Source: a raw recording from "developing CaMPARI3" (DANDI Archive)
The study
CaMPARI is a fluorescent calcium sensor that violet light converts permanently from green to red while calcium is high. It also dims reversibly when it binds calcium, the opposite sign to GCaMP. To develop CaMPARI3, the authors expressed CaMPARI1 and candidate variants in mice with viral vectors and compared them by two-photon imaging of the visual cortex.

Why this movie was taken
It is one of many recordings made for that comparison, here of CaMPARI1 delivered by local AAV injection (mouse C13, P60, sex unknown). Primary visual cortex, 140 µm deep by the recording's name; 950 nm excitation. Left: fluorescence, where a calcium rise darkens a cell. Right: same area, the fall below each pixel's 85th percentile in this clip, in noise units, so dimming appears white. The clip covers 0 to 39.73 s, 150 frames, each averaging 8 raw frames (about 0.27 s per frame), smoothed in time and space. It is an excerpt of a longer recording, placed using the authors' traces, not a random sample. Motion and bleaching are uncorrected; movement, bleaching, stray light, vessel shadows and noise can also appear on the right. Scale, stimuli and the timing of any photoconversion are not recorded; orientation may be rotated or mirrored.

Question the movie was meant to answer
Does CaMPARI1 fluorescence change over time in this field, and if so where, when and for how long?

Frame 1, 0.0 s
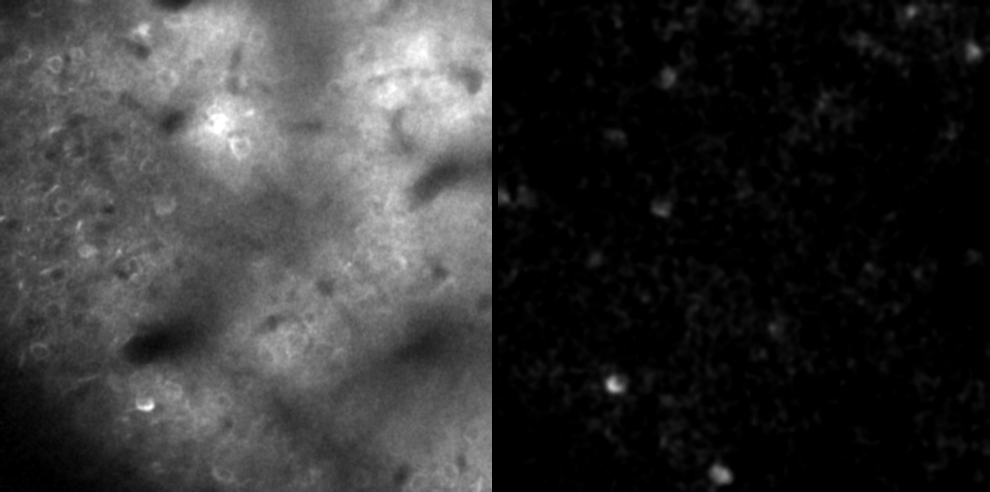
This is the upper layer of mouse visual cortex, probably layer 2/3 at this depth, where excitatory neurons and interneurons sit in a dense felt of dendrites and axons fed by blood vessels. Many neurons carry CaMPARI1 from the virus: their cytoplasm glows as thin rings around dimmer centres, as expected of a sensor largely kept out of the nucleus. Diffuse glow between them probably comes from labelled processes and out-of-focus cells, while the dark bands and blotches are probably vessels or their shadows.

When a neuron fires, calcium enters through voltage-gated channels, binds the sensor's calmodulin and dims it; pumps and exchangers then clear the calcium and fluorescence recovers. The recording asks whether CaMPARI1 reports this reversible cycle in single cells.

Already, a few scattered cell-sized sites are below their own bright reference level. The strongest lies in the lower left part of the tissue and is crescent-shaped, fitting a cytoplasmic signal beside a nucleus; another, near the lower edge, coincides with a ringed soma. These neurons probably have raised calcium, while most of the population shows no clear dimming. When these dips began is unknown, and one frame cannot exclude slight movement or slow drift; recovery will be the test.

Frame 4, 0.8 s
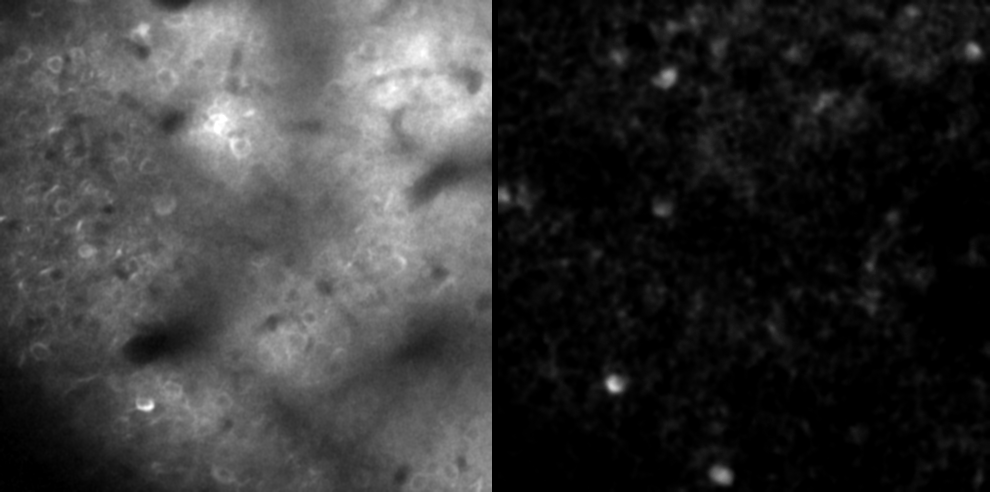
Several neurons in the upper tissue are probably taking in calcium together. The clearest is a ringed soma at upper left, whose dimming strengthens steadily from 0 to 0.8 s and fills a soma-sized patch. A second soma just above and to its left, at rest at 0 s, has dimmed by about a tenth at 0.8 s, and a few other compact sites near the upper edge appear in the same interval. A build-up over several tenths of a second would fit a run of spikes adding calcium faster than pumps remove it, although temporal smoothing blurs the true onset and single spikes cannot be resolved.

The two strongest sites lower down, and a weaker soma between them and the rising cell, hold nearly steady. Their calcium may remain high, or the sensor may be releasing it slowly; none has recovered yet, so a static offset remains possible. The cells thus follow separate time courses, which argues against one shared movement causing all the dips.

A faint, patchy dimming also spreads through the upper neuropil. It could be calcium in many fine processes, but a drop in background light or a slight focus change would look similar; sideways tissue movement is too small to explain it.

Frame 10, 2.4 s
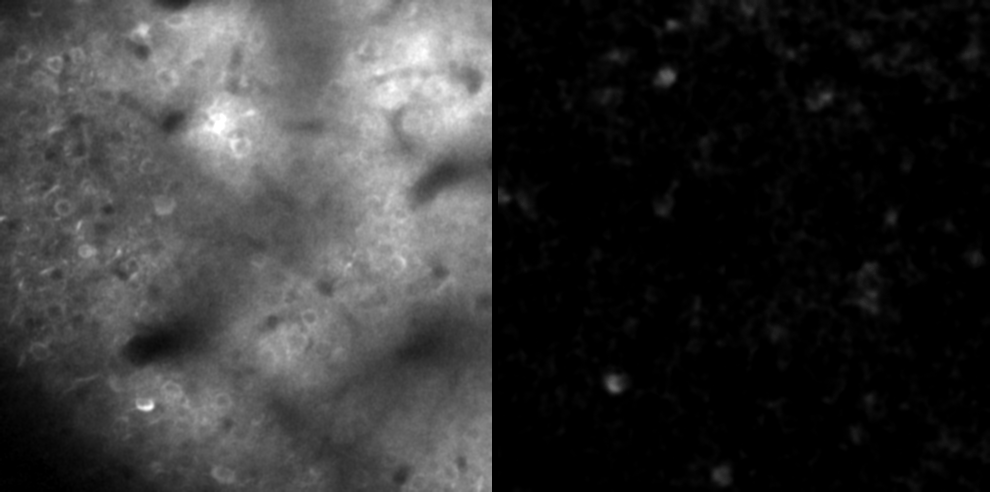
Most active neurons are now probably clearing calcium, while one more begins to load it. The upper-left neuron's dimming stops growing at about 1.1 to 1.3 s, then partly reverses by 2.4 s, so entry has likely fallen below removal by pumps and exchangers; the second upper-left soma and the upper-edge sites that rose with it follow the same course. The neuron at the lower edge recovers further, while the lower-left one stays the most dimmed although it too has weakened. Recovery takes a second or more. CaMPARI1 itself lets go of calcium slowly, at about 0.3 per second when purified [PMC6202339], so the sensor may set much of this pace; slow clearance or some continued firing would look the same.

Against this trend, a faintly ringed soma farther left in the upper tissue darkens by nearly a tenth between 1.6 and 2.4 s. A fall there while the field brightens favours its own calcium rise.

This recovery weakens the idea of a fixed offset for the earlier cells. However, the faint dimming in the upper neuropil also fades, mostly after 1.3 s. Fine processes may be losing calcium together, but a shared rise in background light would also lift the whole field and could exaggerate the recovery of single cells. The somata's unequal pace still suggests cell-specific calcium changes beneath it.

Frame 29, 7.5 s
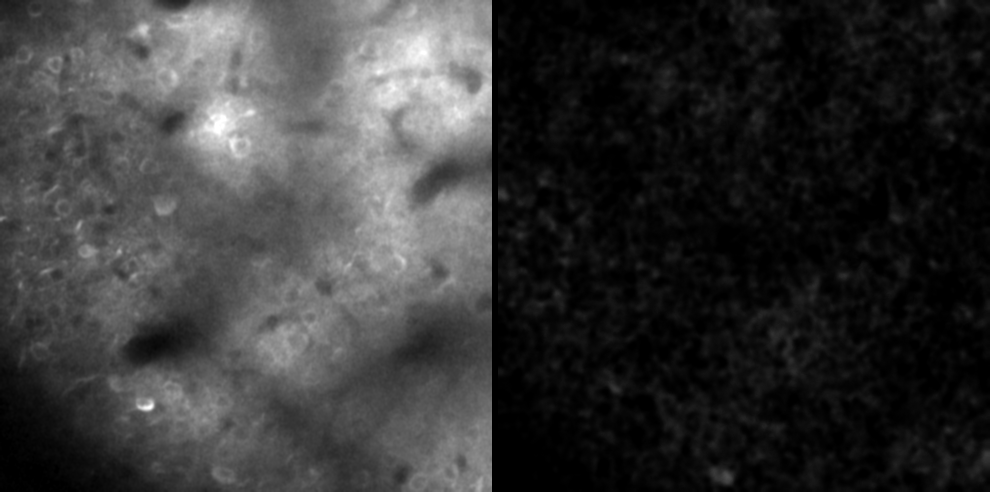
The neurons that were active at the start have finished their cycle, and the same neurons then begin a second one together. Dimming in the lower-left, upper-left and lower-edge cells fades to traces by 4.0 s and is gone by about 4.8 s, so calcium has probably been cleared and the sensor has released it. This reversal argues against a permanent offset. However, from 4.8 to 5.9 s almost the whole field sits at or above its bright reference, which suggests that a shared brightening contributed to the recovery.

From about 6.5 s the fluorescence falls again. By 7.5 s the lower-left and lower-edge somata have darkened by about 13% from their resting peak, the crescent-shaped upper-left soma by about 10% and the ringed soma above it by about 7%, while the field as a whole has lost about 4%. The lower-edge cell looks most advanced in the dimming map partly because the others rested further above their reference and must fall further before they register there.

The neuropil dims weakly across nearly the whole field over the same second. Synchronous input could raise calcium in many axons and dendrites at once, but such a broad, shallow change also fits a small focus shift or a fall in background light. The somatic falls are two to three times deeper, so these cells have probably begun a calcium rise of their own.

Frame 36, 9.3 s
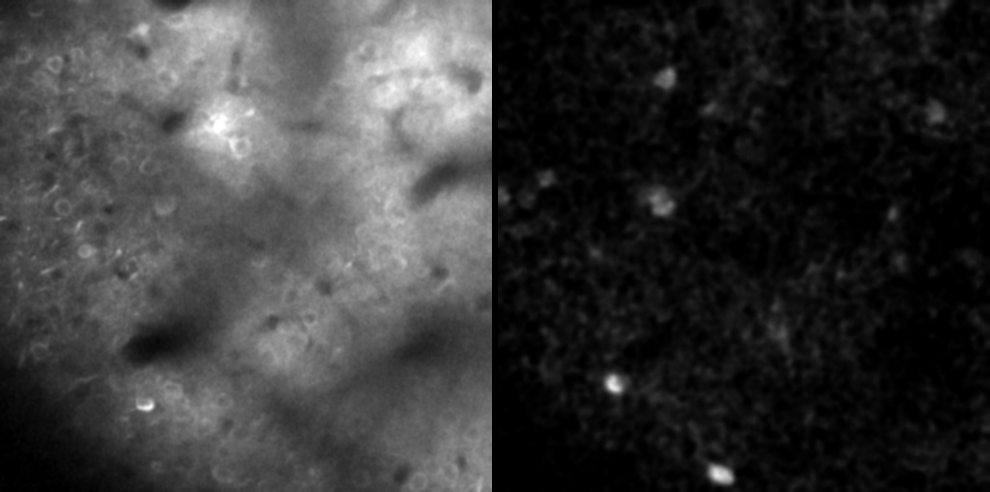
A small group of neurons is taking up calcium at nearly the same time, and it includes those active at the start. The lower-edge and lower-left somata dim side by side, steeply from about 7 to 8.5 s, after which both change little, so calcium entry and removal may be near balance or the sensor slow to follow. A ringed soma in the upper left follows the same course to a dip about half as deep and also levels off by 8.5 s. Below it, the brightly labelled crescent-shaped soma starts with the others but keeps deepening through 9.3 s, visibly darker in the fluorescence itself, and a dimmer neighbour touching its upper side dims with it. Fainter cell-sized dips emerge elsewhere.

The broad neuropil dimming weakens in places as these somata strengthen, and many labelled neighbours stay unchanged. Such opposite trends are hard to explain by a focus shift or falling light, and favour calcium rises in selected cells. The near-common start, followed by different build-up times, suggests shared input, perhaps sensory or spontaneous, driving members of the subset for different lengths of time or with different strength; with stimuli unrecorded, the cause remains open.

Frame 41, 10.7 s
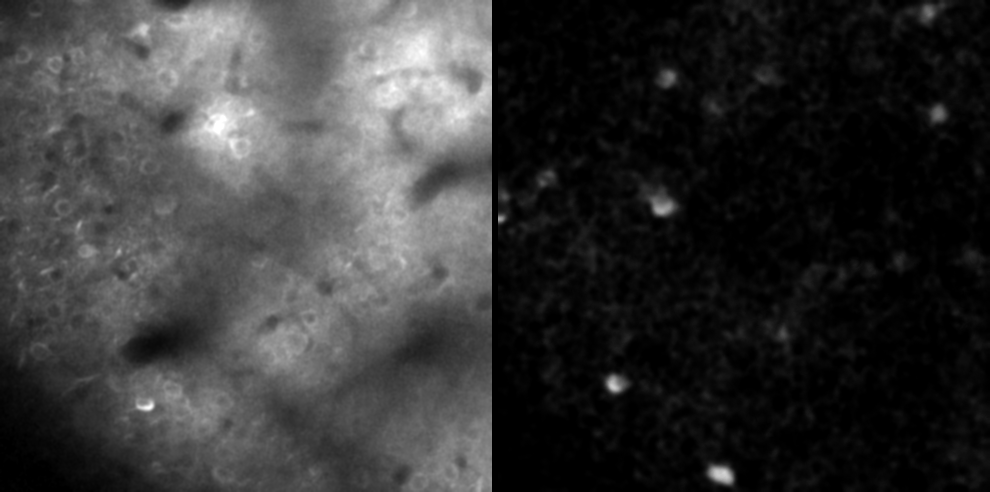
Calcium probably stays high in several neurons while their surroundings recover. The lower-edge soma remains strongly dimmed, so this cell's second episode has lasted nearly four seconds, which suggests continued firing, slow clearance or slow sensor release. The lower-left neuron weakens slightly, a possible start of clearance. The soma below the upper-left ringed cell deepens until about 10.1 s and then levels off, as if entry and removal were coming into balance, while that ringed cell changes little.

Other cells join late: a soma-sized site at the upper right strengthens mainly by 9.9 s, and another near the upper right corner becomes clearer, so recruitment is staggered over more than a second. A spot at the left margin also appears, but a bright process there could simply have shifted out of view.

The neuropil dimming fades, mostly on the right, while these somata persist. This strengthens the case for cell-specific calcium, though slight movement could still explain the lower-left dip's small change of shape.

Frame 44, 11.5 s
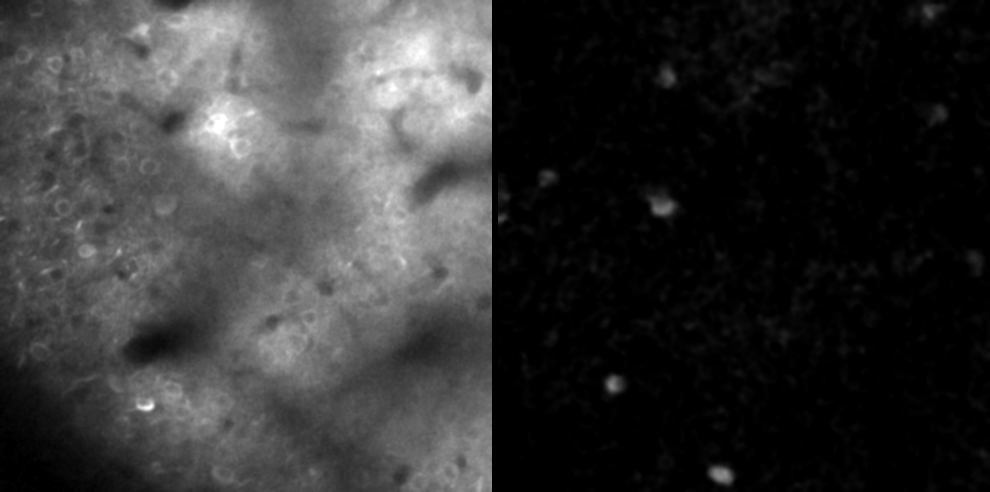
The active neurons have probably passed from balance into net calcium clearance. The lower-edge soma, near its strongest at 10.7 s, weakens through 11.5 s, and the lower-left one continues the decline that had only begun earlier. The soma below the upper-left ringed cell fades slightly less, so its calcium is probably falling a little more slowly or its firing outlasts theirs. Its dip keeps the same crescent shape, as expected of cytoplasm beside a nucleus and less so of a cell sliding sideways. The upper-right soma, a late recruit, is already faint by 11.2 s, suggesting a short episode.

The residual neuropil dimming also falls, so a shared brightening probably exaggerates these recoveries. Still, the pace differs: a small soma-sized site near the left margin barely weakens until 11.2 s, and one at the right margin stands out slightly more as its surroundings recover. The spot on the left margin itself loses roughly a third of its dip, which fits calcium clearance as well as a process moving back into view.

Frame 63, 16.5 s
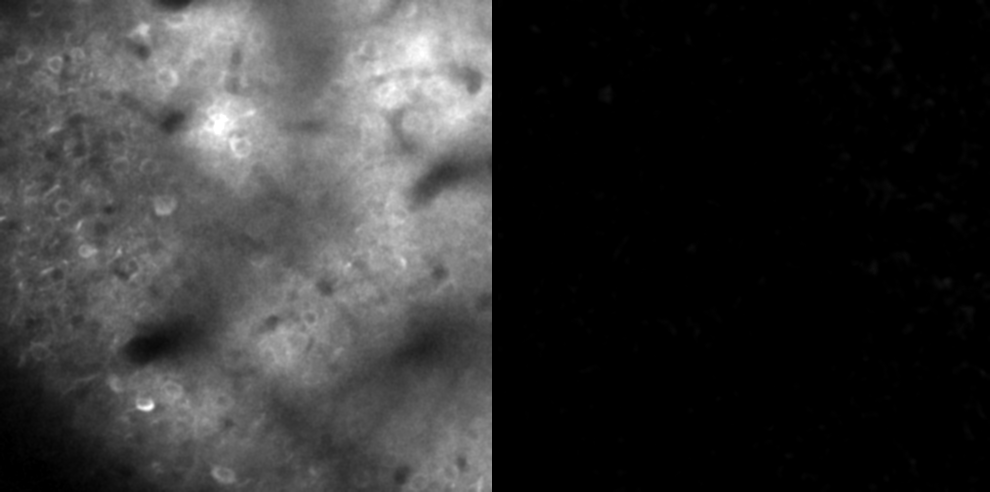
The neurons active since about 7 s complete their second cycle, and activity passes briefly to other cells. Dimming in the lower-edge, lower-left and crescent-shaped upper-left somata falls steeply by 12.3 s and leaves traces at 13.1 s; the last few per cent return over the next two to three seconds. The lower-edge and crescent cells now look visibly brighter in the fluorescence itself, as expected when the sensor releases calcium. Their similar endpoints give little support to my suggestion that the crescent cell's firing outlasted the others. Background dimming faded with them, so shared brightening probably steepened the fall.

As they recover, a different upper-left soma takes up calcium: the faintly ringed one that dimmed weakly near 2.4 s. It starts at about 12.8 s, is darkest near 13.9 s at about 18% below rest, and needs about two seconds to recover by half; roughly a third of its dip remains at 16.5 s. A rise of one second and a slower recovery fit a brief burst read out by a sensor that lets go of calcium slowly. Its ring shape matches cytoplasm around a sensor-poor nucleus, which argues against sideways movement. Weaker, shorter dips at an upper-right site and in a soma at the lower right edge, both near 13.6 s, suggest a small second group, though faint neuropil dimming may contribute. By 16.5 s almost the whole field is quiet.

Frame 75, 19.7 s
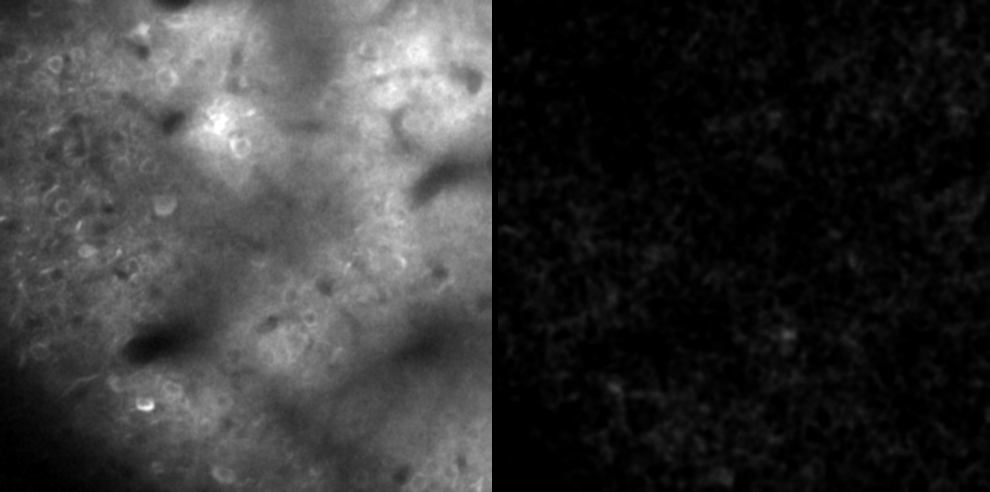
The cortex stays nearly silent for about two seconds, then begins a third round of activity in which somata and neuropil dim together. Through 18.7 s most cells and processes remain near their bright reference, so neurons that fired earlier appear to hold low calcium with the sensor largely unbound; the upper-left ringed soma finishes its slow recovery in this interval.

From about 19 s fluorescence falls nearly everywhere. By 19.7 s the lower-left soma has darkened by about 13% from its resting peak, the lower-edge soma by about 10% and a soma-sized site in the lower central tissue by about 9%, while the field has lost about 2%. The crescent-shaped cell has fallen by about 6% and the ringed cell above it hardly at all. These falls are too deep to be the shared haze alone, so calcium is probably rising in these somata already, although the dimming map still shows them faintly because they had rested above their reference.

The neuropil signal is patchiest in the lower tissue and toward the right, weaker in the upper left. Axons and dendrites may be loading calcium from shared synaptic input; a focus shift could also be patchy. The steepest part of the field-wide fall comes about 12 s after the one near 7 s, with the same somata leading in depth, which hints at a repeating drive.

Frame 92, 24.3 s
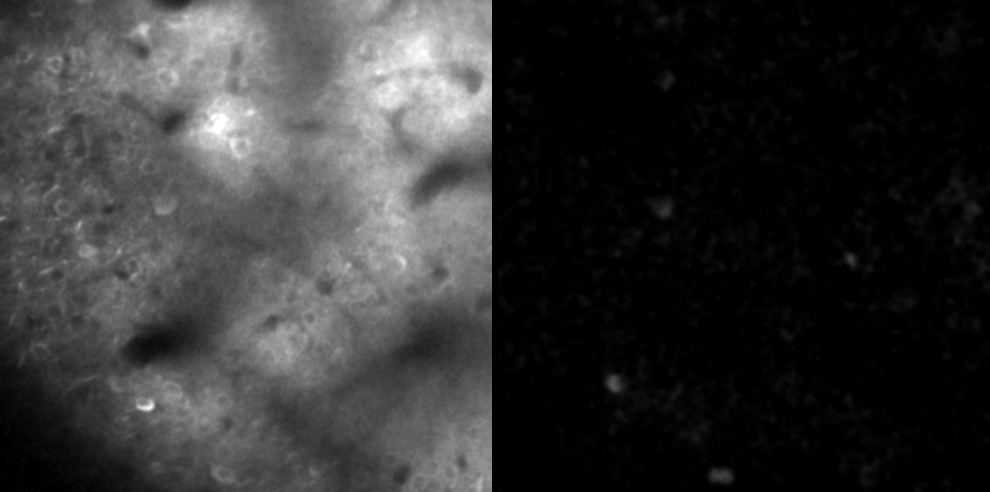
The third round is real somatic activity as far as the fluorescence can show, and it again recruits the neurons of the second. The lower-edge and lower-left somata are clearly dim by 20.5 s, the upper-left ringed cell by 21.3 s, and the crescent-shaped soma below it pauses and then strengthens mainly after 21.3 s. Calcium entry therefore seems to outpace removal for three to four seconds from the start near 19 s, although slow sensor binding could stretch the rise. The repeated membership and the late deepening of the crescent cell suggest shared input or coupling within a subset, rather than random firing.

The lower-edge and lower-left dips are strongest near 22.7 s, while the crescent cell holds until 23.5 s. All four then weaken by 24.3 s, so clearance has probably begun, though the neuropil haze almost vanishes too and shared brightening likely exaggerates the fall. One small site right of centre persists against this recovery, which fits its own calcium signal, but its fluorescence has been sinking slowly since about 17 s, so slow drift is also possible. The lower central site flagged at 19.7 s stays weak and diffuse, so it was probably not a strong somatic response.

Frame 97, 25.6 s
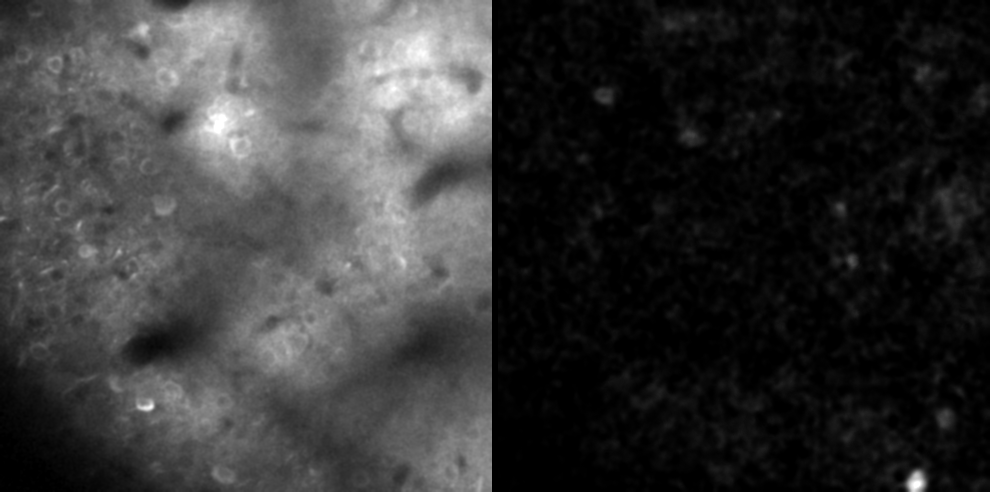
Activity passes from the third-round neurons to a different set of cells. The lower-left, lower-edge and crescent-shaped somata fade to near-background by about 25.1 s, so their calcium has probably been cleared. Meanwhile a cell-sized site at the bottom edge, far to the right, begins to dim at about 24.4 s and becomes the strongest dip by 25.3 s, losing about a quarter of its fluorescence by 25.6 s. This is faster than the third round's build-up of three to four seconds and suggests a brief burst of spikes. The tissue shifts sideways by far less than a cell width, so a structure slipping across the field edge is an unlikely explanation.

Three weaker dips rise with it from about 24.5 s: a soma just above that site, a ring-shaped one at upper left and another below and to its right. The ring and the bottom-edge cell are the same somata that dimmed after the second round, near 13.6 to 13.9 s, about 12 s earlier. A second group that fires as the first recovers thus appears to recur. Neuropil dimming also returns, most densely near the right margin, so shared input or a focus shift may add to these dips. The small site right of centre persists throughout and gains a fainter neighbour, supporting a local signal there.

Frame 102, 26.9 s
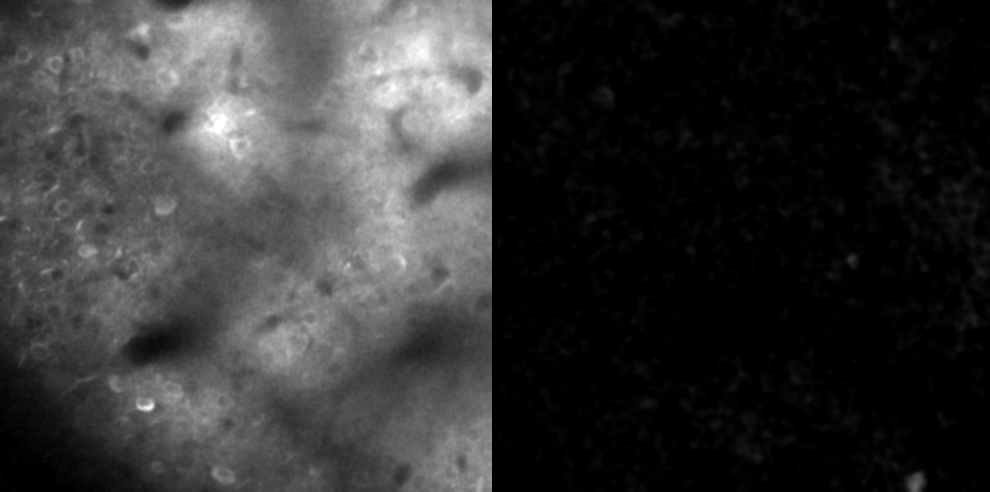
The small group that took over at about 25 s is now probably clearing its calcium. The bottom-edge cell holds most of its dip until about 26.1 s, then weakens steadily and is about half recovered at 26.9 s. A rise of about a second followed by a longer fall fits a brief burst of spikes and then slower calcium removal or sensor release. The smooth fading at a fixed position makes a structure slipping over the field edge still less likely.

The other cells recover in step with it. The soma just above it, the ringed soma at upper left and the one below and to its right all pass half recovery between 26.7 and 26.9 s, about a second after their peaks; they look nearly gone earlier only because their dips were shallower. Such similar pacing points to a common limit, either the sensor's release of calcium or similar clearance in each cell. Neuropil dimming also falls, last near the right margin, so shared brightening probably hastens all these recoveries. The small site right of centre weakens yet outlasts its neighbour and surroundings, which suggests sustained local calcium, though a slight local displacement remains possible.

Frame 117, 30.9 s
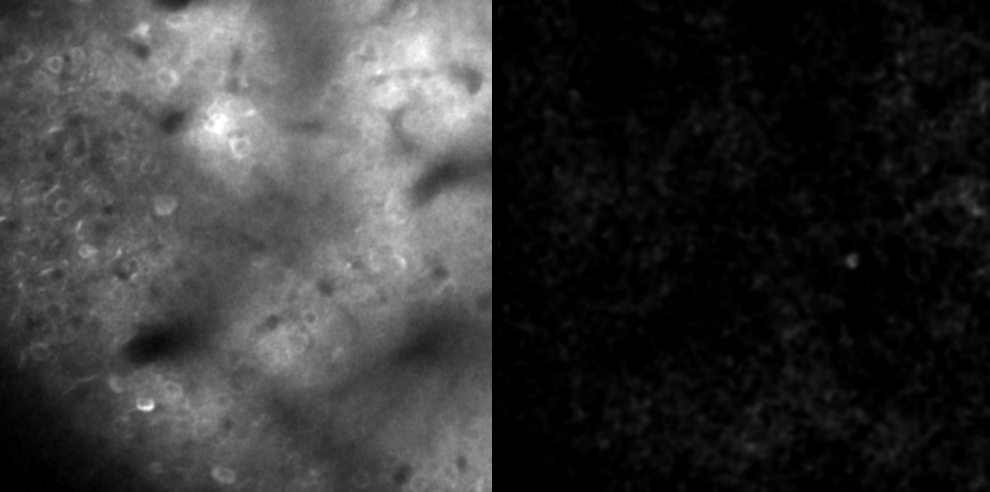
The active neurons complete their calcium cycles, and from about 28.5 to 30.5 s no soma shows a clear new rise. The bottom-edge cell, still half dimmed at 26.9 s, keeps about a quarter of its dip at 27.7 s and is recovered by about 29 s, so its whole episode lasted between four and five seconds. The lower-edge, lower-left and crescent-shaped somata stay near their bright reference, with calcium probably low.

The small site right of centre behaves differently: instead of recovering, it holds a dip of about a tenth from 27 to 30.4 s and then deepens slightly as the surrounding neuropil dims. Sustained calcium in a small cell or process is possible. However, it is smaller than most somata and lies among fine bright processes, so I now give slow drift of a bright structure more weight than before.

Neuropil dimming lingers near the right margin and in the lower tissue, which could be regional input or slow tilt. From about 30.4 s it spreads across the field. By 30.9 s the lower-left soma and the lower central site have already fallen by about 5%, more than the field, so another round is probably beginning in cell bodies and neuropil together.

